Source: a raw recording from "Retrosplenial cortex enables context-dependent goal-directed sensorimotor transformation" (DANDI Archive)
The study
Thirsty head-fixed mice learn to lick for water within 1 s of a 3 ms single-whisker deflection, but only in one of two background noises, which alternate every 20 trials; licking after a tone is always rewarded. The authors ask how context changes the flow of cortical activity from sensation to movement.

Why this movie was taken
It is one of many recordings, here a calcium-insensitive control. Left dorsal cortex of an awake mouse is imaged through the cleared skull by widefield fluorescence; single cells are not resolved. The marker is GFP (line inferred), so brightness changes reflect blood, movement or stray light, not calcium. One grey panel shows dF/F minus each pixel's 25th percentile, from -1.4% (black) to +4.6% (white), without haemodynamic, motion or bleaching correction. Anterior is right, lateral up, midline at the bottom; the top right corner is outside the brain. Approximate atlas positions (x from left, y from top, %): whisker S1 36,42; tongue/jaw S1 61,41; whisker M1/M2 70,81; retrosplenial 43,90. Brown noise (whisker not rewarded); whisker deflections at 2.9, 10.2 and 21.0 s, no lick response recorded; other movements are not listed. 200 frames, 0 to 29.85 s, 0.15 s apart, each averaging 15 raw frames; smoothed, enlarged 2x. Pixels are 27.8 µm (unclear whether before enlargement).

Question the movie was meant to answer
Without a calcium indicator, does brightness change across the cortex, where and when, and is any change related in time to the whisker deflections?

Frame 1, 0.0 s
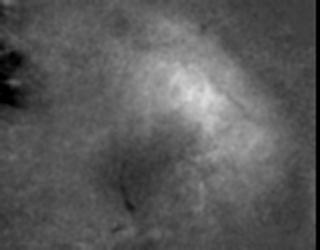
The left dorsal cortex of this awake mouse expresses GFP, whose own brightness does not follow calcium, so any change must come mainly from what lies between GFP and the camera. Haemoglobin absorbs both the excitation and the emitted light: when active neurons, arousal or vasomotion dilate pial and parenchymal vessels, local blood volume rises and GFP dims, typically over about a second or more, while constriction or washout brightens it. Normally a whisker deflection drives whisker S1 through brainstem and thalamus, then whisker motor cortex; here only the vascular or movement echo of that could appear. The recording therefore tests how much such signals could mimic calcium activity.

No deflection has come yet, but the cortex is already uneven. GFP is brightest over tongue/jaw S1, in a band that continues anteromedially toward frontal cortex, whereas whisker S1 is intermediate and the medial parietal cortex is darker. Probably the orofacial territory holds less blood than at its dimmer moments, and the medial region more, perhaps after earlier movement. Thin dark lines medially look like surface vessels that have widened or shifted. Displacement or early bleaching could contribute, and one frame cannot separate them.

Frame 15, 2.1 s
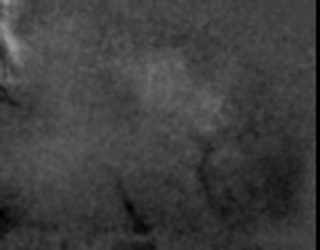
The cortex first brightens almost everywhere at once, then orofacial and frontal cortex lose light, probably as they fill with blood that absorbs it. At 1.2 s whisker S1, limb sensorimotor and posterior parietal cortex gain about 0.9-1% within a single 0.15 s frame and tongue/jaw S1 about 0.8%, while tissue outside the brain does not change. Vessel tone cannot act that fast, and the flat signal outside the brain argues against a lamp flicker; brain movement, or activity-dependent fluorescence if the inferred GFP line is wrong, could do it.

Tongue/jaw S1 then falls by nearly 3% to 2.1 s. Frontal cortex darkens first, already below its surroundings at 1.8 s. This late, regional fall argues against bleaching, and dilation after a spontaneous movement, arousal or vasomotion could cause it. All of it precedes the first deflection at 2.9 s, so the whisker stimulus did not.

Two dark vessels running toward the midline sharpen between 0.3 and 0.8 s, perhaps veins near the sagittal sinus. Fine branches between whisker and tongue/jaw S1 stand out bright by 1.8 s, then fade, possibly vessels briefly holding less blood, though displacement could also shift their edges. The medial parietal dark patch has largely evened out.

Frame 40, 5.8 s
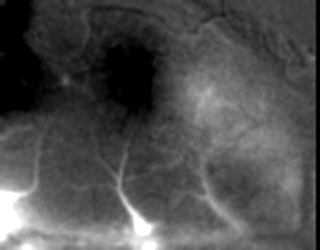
The whole cortex jumps in brightness in the very frame that spans the 2.9 s deflection, so this trial cannot be dismissed on timing alone. Tongue/jaw S1 has just reached its darkest, at 2.6-2.7 s. At 2.85 s whisker S1, limb sensorimotor and posterior parietal cortex then gain 0.8-1% within 0.15 s, while orofacial cortex gains less and recovers gradually to 4.5 s. A whisker echo in blood is unlikely: the rise is immediate, covers nearly all cortex with no excess at whisker S1 over its surroundings, and brightens where hyperaemia would dim. A near-identical jump at 1.2 s had no stimulus, so coincidence or a startle-like movement is more likely.

A second cortex-wide rise follows at 4.65-4.8 s, about 1.4% over two frames. From 5.3 s a dark patch then grows at the anterolateral side of whisker S1 and reaches the display's dark limit. Local dilation could explain it; pial arteries of awake mice were widest 1.3-2 s after a brief whisker stimulus (PMC7481125), so a start 2.4 s after the deflection is late.

At 5.7-5.8 s the medial veins flip from dark to bright as posterior cortex goes dark laterally and saturates medially. Probably a body movement displaced the brain or pressed blood from surface veins; stray light could look alike.

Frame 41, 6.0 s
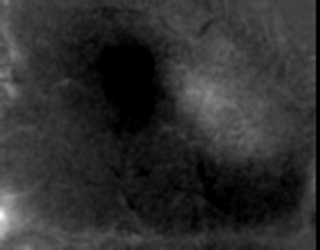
Nearly the whole cortex loses about 0.6-1.4% of its light within a single 0.15 s frame, as the sudden event of the last moments ends. The medial veins lose their bright outline, dark segments return along the anterior one, lateral posterior cortex recovers from black and the medial posterior glare shrinks to the edge. Tongue/jaw S1 falls by about 0.9% and whisker M1/M2 by more than 2%, ending below their levels before the veins flashed. Vessel tone cannot change that fast, so release of a brief displacement or of stray light fits better than veins refilling.

The dark patch over anterolateral whisker S1 survives this reversal, as it survived the onset, so it is probably real local blood volume absorbing GFP's light. Its apparent widening needs no further filling, since dimming the whole cortex darkens its borders too. Dilation after whisking or other whisker-related activity could produce the patch. The deflection was 3.1 s ago, late for its own vascular response, so spontaneous movement remains at least as likely.

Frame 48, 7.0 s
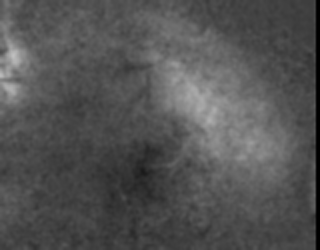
Blood is probably washing out of whisker S1 and medial frontal cortex, so haemoglobin absorbs less of the GFP light. The dark patch over anterolateral whisker S1 holds through 6.2 s, shrinks at 6.3 s and is almost gone by 6.8 s, a rise of at least 1.5-2%. Part of the last gain is not local: at 6.75 s most of the cortex brightens by about 0.5% in one frame, too fast for vessels. Whisker M1/M2 recovers less steadily, dipping again at 6.6 s, and a weak dark area remains in medial cortex between the two. The staged recovery supports a transient blood-volume increase of about 1.5 s, though that is brief for functional hyperaemia.

Tongue/jaw S1 brightens by roughly 1.5%, and its bright band extends laterally and toward frontal cortex, so the vessels here may be constricting or draining too.

The medial veins darken at 6.6-6.8 s and vanish by 6.9 s, while the posterior edge flips repeatedly, so brief movements probably continue. No deflection has occurred since 2.9 s; nothing here is time-locked to one.

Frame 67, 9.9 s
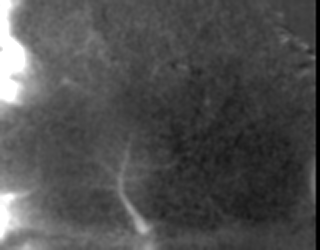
Blood volume probably falls and then rises across the orofacial cortex, with whisker S1 following. Tongue/jaw S1 and frontal cortex brighten to about 8.0 s, as whisker S1 joins them and the dark medial patch fades. By 9.0 s the same orofacial band is nearly dark, a loss of about 3.4% since 8.0 s. Medial parietal cortex stays relatively bright until 9.4-9.6 s, then it and whisker S1 dim by 9.9 s, with limb sensorimotor cortex falling most, while the orofacial band recovers only slightly. This ordered spread favours regional vessel dilation over rigid displacement or bleaching, perhaps after orofacial movement. However, most of the fall takes about 0.6 s, fast for blood, so movement, or activity-dependent fluorescence if the inferred GFP line is wrong, remains possible.

At 9.6 s the medial vein brightens along its branches and the posterior edge saturates within one frame, repeating 5.8 s, and both persist to 9.9 s. This suggests another brief movement, and it begins before the medial cortex dims. All this precedes the 10.2 s deflection, so the whisker cannot have caused it; later dimming cannot automatically be credited to that stimulus.

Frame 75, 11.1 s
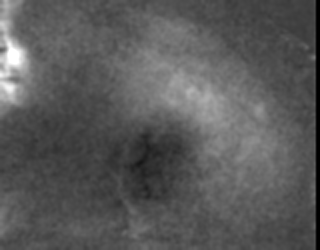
Blood is probably draining from orofacial and frontal cortex while a smaller medial region stays filled. The medial veins' outline and glare fade by 10.2 s, taking light from nearly the whole cortex and ending a probable movement. Tongue/jaw S1, the frontal band and whisker M1/M2 then gain roughly 2% by 11.1 s, as expected if less haemoglobin absorbs GFP's light. The dark region, anteromedial to whisker S1, probably over limb sensorimotor cortex, is already forming at 10.1 s, is deepest at 10.2-10.4 s, then shrinks and partly recovers. Dark branching lines inside it suggest dilated surface vessels, perhaps after limb or body movement, though shifted vessel edges could look similar.

The 10.2 s deflection falls within this sequence. The limb patch precedes it, but the main orofacial and frontal rise begins only in the first frame after it, so timing alone does not exclude a link. Similar rises began near 4.5 and 6.2 s without a stimulus at that moment, and recovery from an orofacial trough is what preceded each. Whisker S1 gains nothing over its surroundings in the first 0.6 s, so no local whisker-evoked response is evident, although a slower vascular one could still be developing.

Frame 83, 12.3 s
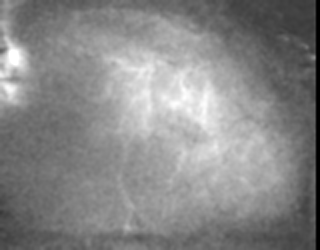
Blood is probably draining from most of the dorsal cortex, so haemoglobin absorbs less GFP light. Between 11.3 and 11.8 s the limb sensorimotor patch loses its dark branches and fades, while tongue/jaw S1 brightens and the bright zone spreads into anterolateral whisker S1 and frontal cortex. Fine branches there turn bright from 11.6 s and stand out by 12.3 s, as expected if surface vessels narrow and absorb less; shifted vessel edges remain possible.

The last step differs. From 12.2 to 12.3 s nearly the whole cortex gains 0.7-1.1%, including medial parietal cortex, while tissue outside the brain barely changes. It repeats the jumps at 1.2, 2.85 and 4.65 s. It is too fast and widespread for vessel tone alone; brain movement, or activity-dependent fluorescence if the line is not GFP, could cause it, and nothing here separates the two.

The slow rise continues the recovery that began just after the 10.2 s deflection, but it is as large in limb sensorimotor as in orofacial cortex, smaller in whisker S1, and opposite to the dimming expected from whisker-evoked hyperaemia. I therefore see no clear whisker response.

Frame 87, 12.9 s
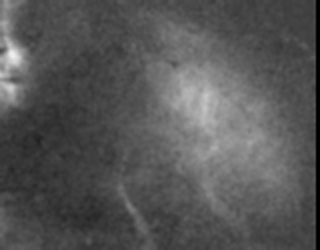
The brightness gained at 12.3 s drains away from the whole cortex together, and posterior cortex and whisker S1 then sink further, probably as blood refills them. Every region starts falling in the next frame, so no origin or direction of spread can be read from it. By 12.9 s whisker S1 has lost about 2.2%, tongue/jaw S1, limb sensorimotor and posterior parietal cortex about 1.5%, and frontal cortex about 1.1%. Posterior parietal cortex looks dark first only because it was dimmer at the start, and orofacial cortex stays bright because it began brightest. A rise within one frame followed by a decay over about half a second is not what a single displacement and return would give, unless the brain settles slowly.

The fine bright branches over whisker S1 fade by 12.8 s, and a short dark segment sharpens at its anterolateral side, as expected if surface arteries re-dilate. The medial vein stands out from 12.4 s, and a second bright line crosses near whisker M1/M2 from 12.6 s; these veins dim less than the tissue around them.

Whisker S1 falls over 2 s after the 10.2 s deflection, together with the rest of the cortex, so a whisker-evoked origin is unlikely.

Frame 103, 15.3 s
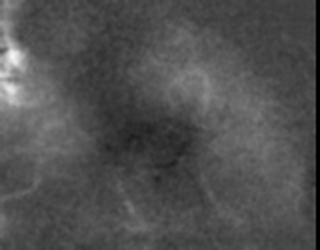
Whisker S1 swings down, up and down again, but the upstroke is too abrupt to be blood alone. Haemoglobin probably dims GFP most along lateral whisker S1 at 13.3-13.5 s, while frontal cortex loses its brightness too. Then at 13.65-13.8 s whisker S1, limb sensorimotor and posterior cortex regain nearly 2% within two frames, with smaller gains in orofacial and frontal cortex and none outside the brain. This is another of the cortex-wide jumps, like 12.3 s. Fine branches turn bright by 14.1 s, as would follow if surface arteries narrowed, or if those pixels moved.

Dimming returns over about a second: at 14.8 s it spans whisker S1 and the cortex anteromedial to it, while posterior parietal cortex stays bright. By 15.3 s orofacial cortex has recovered, leaving a medial dark patch with dark branches, much like the limb patch near 10.4 s. That slower, regional half of the cycle fits local arterial filling, perhaps after a brief body movement.

These swings come 3-5 s after the 10.2 s deflection, and their repetition suggests spontaneous origin.

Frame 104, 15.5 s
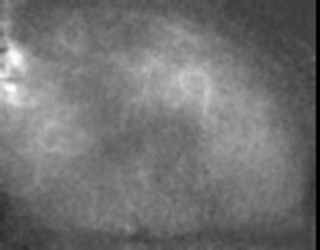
Nearly the whole dorsal cortex brightens at once, within about 0.15 s, far too fast for blood to drain through changing vessel tone. Limb sensorimotor cortex, tongue/jaw S1 and whisker S1 gain about 1.4-1.5%, and posterior parietal and frontal cortex about 1-1.1%. Tissue outside the brain barely changes, which argues against a flicker in the illumination. The midline strip gains only about 0.2%, and the posteromedial corner darkens by about 0.6%. A brain that lifts or tilts could produce that gradient, though this is a guess; the brightening itself is smooth and shows no paired bright and dark vessel edges, so activity-dependent fluorescence remains possible if the inferred line is wrong.

The dark branches in the limb patch disappear in the same step. The medial veins lose their bright outlines mainly because they gain less light than the tissue around them. The patch remains faintly darker than its surroundings, so a slower blood component may persist.

The step resembles 1.2, 2.85, 12.3 and 13.65 s, and it comes over 5 s after the last deflection, so it is not whisker-locked.

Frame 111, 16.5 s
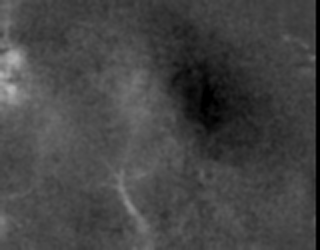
Arteries supplying orofacial cortex probably dilate, filling it with blood that absorbs GFP's light. Tongue/jaw S1 is still bright at 15.6 s, dims from its anterolateral side by 15.9 s, and is nearly black by 16.5 s, a loss of about 3-4%. A looping surface vessel there is bright at first, fades with the tissue, and leaves the darkest streak where its straight segment ran. Such a reversal in place fits a narrow artery widening, though displacement could also shift its edges.

Whisker S1 holds out until about 16.4 s, then fades, repeating the orofacial-first order before 9.0 s. With deep minima near 2.7, 9.0 and now 16.5 s, slow vasomotion (about 0.1 Hz in other work) or recurrent orofacial movement is plausible.

Medial veins brighten together at 15.8 s while tissue dims; by 16.5 s only the middle one remains clear. Their abrupt onset suggests movement too. The last deflection was 6.3 s ago, so none of this is whisker-locked.

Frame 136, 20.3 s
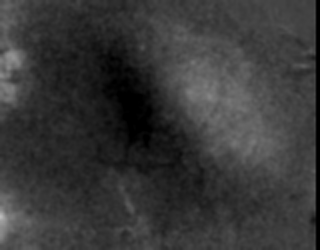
Blood probably fills and then drains from orofacial and frontal cortex before filling whisker S1, where haemoglobin absorbs GFP's light, with one abrupt cortex-wide jump between. Tongue/jaw S1 is darkest at 16.7-17.0 s, and whisker S1 dims with it. At 17.1 s nearly all of the cortex regains about 1% within one frame, whisker S1 returning to bright, so this first part of the recovery is too fast for washout. The rest is gradual: tongue/jaw S1 gains about another 1.3% from 17.1 to 19.1 s, which does fit blood draining.

Whisker S1 stays fairly bright until 19.1 s, then loses roughly 2%. Its anterior side is nearly black by 20.3 s, with dimming into limb sensorimotor and posterior parietal cortex while orofacial cortex stays bright. Such opposite behaviour in neighbouring areas argues against bleaching or uniform stray light; regional dilation, perhaps after movement, is more likely, though brain tilt could contribute.

Two medial veins stay bright to about 19.5 s, then fade as whisker S1 darkens, so lower venous volume or a held displacement fits better than a momentary jerk.

This deep whisker S1 minimum precedes the 21.0 s deflection, so a non-calcium signal resembling a response can arise without that stimulus.

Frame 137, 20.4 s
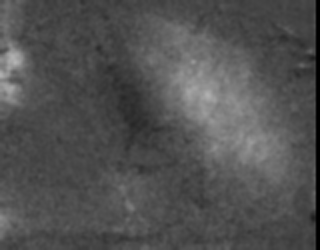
Nearly the whole dorsal cortex brightens by about 1% within one 0.15 s frame, much too fast for blood to drain, so a small brain movement is a likely cause, though this map does not prove displacement. Whisker S1 rises from black to dark grey; tongue/jaw S1 and limb sensorimotor cortex gain as much, and posterior parietal and frontal cortex about 0.8%. Tissue outside the brain barely changes, the midline strip gains only 0.2%, and the posteromedial corner darkens slightly, much as at 15.5 and 17.1 s. The recurrence suggests the same kind of event, perhaps a lift or tilt, though its cause is a guess.

The regional map survives the step: whisker S1 and limb sensorimotor cortex remain darker than orofacial cortex, and a dark branch persists between them. That remaining contrast is probably blood volume, with haemoglobin absorbing GFP's light.

The step comes about 0.6 s before the 21.0 s deflection, so the stimulus cannot have caused it, but it does shift the pre-stimulus baseline.

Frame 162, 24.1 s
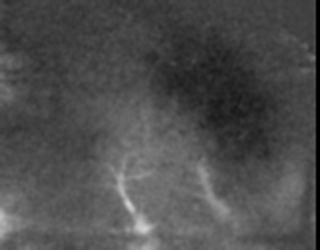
Blood probably refills orofacial cortex, then lateral cortex, around a sudden brightening of the whole cortex 1.4 s after the deflection. Tongue/jaw S1 is already dimming by 21.0 s and loses about 2% by 22.0 s, the frontal band with it. The deflection itself leaves whisker S1 almost unchanged: it gains about 0.3% by 21.3 s, continuing an earlier rise.

At 22.35-22.5 s nearly all cortex then gains about 1.4% in two frames, whisker S1 most, reaching its peak with bright fine branches. Such jumps have come at 1.2, 12.3, 15.5 and 20.4 s without a stimulus at that delay, so this one is probably spontaneous, from movement or, if the line is not GFP, activity. Whisker S1 loses the whole gain and more, about 3%, by 23.6 s, when lateral posterior cortex and lateral whisker S1 turn nearly black along branching lines, suggesting dilated middle cerebral artery branches. This centres lateral to whisker S1 and largely reverses by 24.1 s, so a whisker-evoked response is unlikely. Tongue/jaw S1 darkens again after 23.9 s.

The medial veins stay bright from 21.0 s, lose contrast as the tissue jumps, and are brightest at 22.9 s, even while lateral cortex darkens; reduced venous volume or sustained displacement could explain this.

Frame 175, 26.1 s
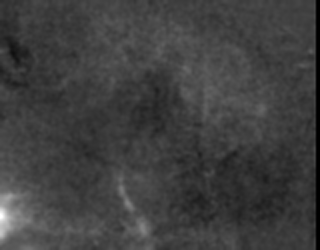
Blood probably drains from orofacial cortex while the cortex medial to it fills, so haemoglobin now absorbs more GFP light in the medial area. Tongue/jaw S1 and the frontal band are darkest at 24.4-24.8 s, then gain about 1.2% by 26.1 s. Meanwhile the bright medial cortex between whisker S1 and M1/M2 loses roughly 1%, mostly by 25.5 s. A dark remnant persists at the anterior border of whisker S1, and whisker M1/M2 darkens by 26.1 s. This succession resembles 9.0-10.4 s, and deep troughs 6-8 s apart support slow vasomotion or recurrent orofacial movement.

The medial veins fade alongside the medial tissue from 25.2 to 25.5 s. At 25.65 s they flash bright for a single frame, while the lateral posterior edge turns black and the medial and frontal margins brighten, a small version of 5.8 s. By 26.1 s the anterior vein has vanished. A change on and off within 0.3 s is movement or stray light, not venous emptying.

The last deflection was over 3 s before this trough, and the same pattern occurs without one, so a whisker-evoked origin is unlikely.

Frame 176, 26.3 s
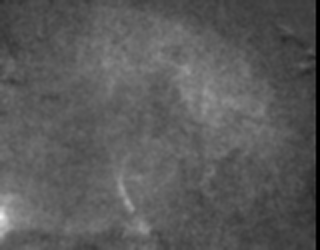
Nearly the whole dorsal cortex gains about 0.8-1% within one 0.15 s frame, so a small brain movement, or activity-dependent fluorescence if the line is not GFP, is again more likely than blood leaving the vessels. Whisker S1, limb sensorimotor cortex, tongue/jaw S1 and whisker M1/M2 all rise together. Tissue outside the brain barely changes, which argues against an illumination flicker. The midline strip gains only about 0.3% and the posteromedial corner dims slightly, while short dark edges sharpen at the anterolateral border, as a shift or tilt could produce.

Jumps like this recur through the recording, among them 1.2, 2.85, 13.65, 15.5, 17.1, 20.4 and 22.35 s. They arrive whether orofacial cortex is bright, as at 1.2 and 20.4 s, or dark, as at 2.85 and 17.1 s, so they do not depend on its blood cycle. A recurrent small postural movement is a plausible guess. The regional pattern survives, with orofacial cortex brightest and a fainter dark patch at the anterior border of whisker S1, probably residual blood absorbing GFP's light.

The last deflection was 5.3 s earlier, so the step is not whisker-locked.

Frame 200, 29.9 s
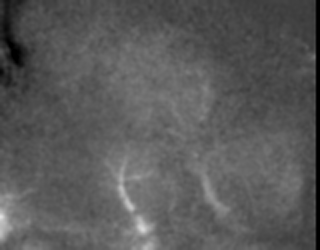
Blood probably drains from, then refills, orofacial and frontal cortex, so haemoglobin absorbs less GFP light and then more. The cortex-wide jump continues to 26.4 s. A band through anterior whisker S1, tongue/jaw S1 and frontal cortex then brightens further, tongue/jaw S1 by another 1.2% to 27.8 s, while posterior cortex stays dim. The cortex anterolateral to tongue/jaw S1 fades first and is darkest near 28.7 s, with a sharp border that may mark an arterial territory. Tongue/jaw S1 follows, losing about 2% by 29.0 s, and anterior whisker S1 loses about 1%. Whisker S1 itself hardly changes until the last 0.3 s, and by 29.9 s most contrast has evened out.

This shallower trough comes only about 4 s after the last, so the 6-8 s spacing I proposed is less regular.

The medial veins, already bright, flash at 27.0 s and stay bright, as the lateral posterior edge goes black and stays so; a held displacement is likelier than venous emptying.

The orofacial peak comes over 6 s after the last deflection. Of the three deflections, only the first coincides with a cortex-wide jump, and none is followed by a local change at whisker S1.

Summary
GFP in this awake mouse's cortex does not report calcium, so its brightness probably follows haemoglobin absorption, brain position and stray light. Three kinds of change overlap. Slower regional swings, probably of blood volume, dominate orofacial cortex: tongue/jaw S1 and frontal cortex are bright at 0.0 and 7.0 s and darkest near 2.7, 9.0, 16.8 and 24.4-24.8 s, with a shallower trough near 28.7 s. Neighbouring areas often follow different schedules: limb sensorimotor cortex darkens at 10.4 and 15.3 s, whisker S1 at 5.8 and 20.3 s, both while orofacial cortex is bright or recovering. Abrupt jumps brighten nearly all cortex by about 0.8-1% in one frame at 1.2, 2.85, 4.65, 12.3, 13.65, 15.45, 17.1, 20.4, 22.35 and 26.25 s, several continuing into the next frame; their cause is not shown. Brief flashes of the medial veins and posterior edge (5.7-5.8, 9.6-9.9, 25.65 s) are probably movement or stray light. By 29.9 s the regional contrast has mostly evened out, but the medial veins are bright. Some declines took about 0.6 s, so blood and movement are not fully separated.

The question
Partly answered. Brightness clearly changes without a calcium indicator: by 3-4% in orofacial cortex (8.0-9.0, 15.6-16.8 s), by 2-3% in whisker S1 (12.3-13.4, 19.1-20.3, 22.6-23.6 s), and also in limb, frontal and posterior cortex, veins and edges. I saw no change consistently following the deflections. A cortex-wide jump falls in the frame spanning the 2.9 s deflection, but none accompanies 10.2 or 21.0 s; with at least ten such jumps in 30 s, one coincidence is unremarkable. Orofacial and frontal brightening starts just after 10.2 s, yet orofacial cortex is dimming at 21.0 s. Whisker S1 shows no clear change against its surroundings after any deflection. Later dimming in or beside whisker S1 (5.3, 12.9, 23.6 s) had different delays and patterns. Three deflections on a moving baseline cannot exclude a small response; trial averaging is needed. The inferred line also leaves the cause unproven.

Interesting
1. Orofacial cortex dims repeatedly, the first four troughs 6-8 s apart, often before whisker S1. Vasomotion in awake mice spans 0.05-0.25 Hz (PMC12361817), and facial and body fidgeting also drives spontaneous haemodynamic signals (PMC8802326). Moderately sure of the pattern, unsure of the cause, since the last interval was about 4 s. Test: longer recordings with green reflectance and face video, comparing trough times with jaw movement and pupil size.

2. Nearly the whole cortex jumps by about 1% in one frame at least ten times, often 1.4-2.1 s apart, while tissue outside the brain barely changes. No equally widespread one-frame fall occurs, and the jumps are smooth, without paired vessel edges, so a simple shift and return does not fit well. Another recording of this mouse shows similar jumps. Fairly confident it is not vessel tone; postural movement or activity-dependent fluorescence remain open. Test: register the raw frames to skull and vessels, track posture and illumination, and confirm the genotype.

3. Medial veins brighten while nearby tissue dims (15.8, 22.9 s) and stay bright from 27.0 s. Venous emptying or sustained displacement could do this; I favour displacement, with low confidence. Test: measure vein width and position in raw frames, or image labelled plasma by two-photon microscopy.

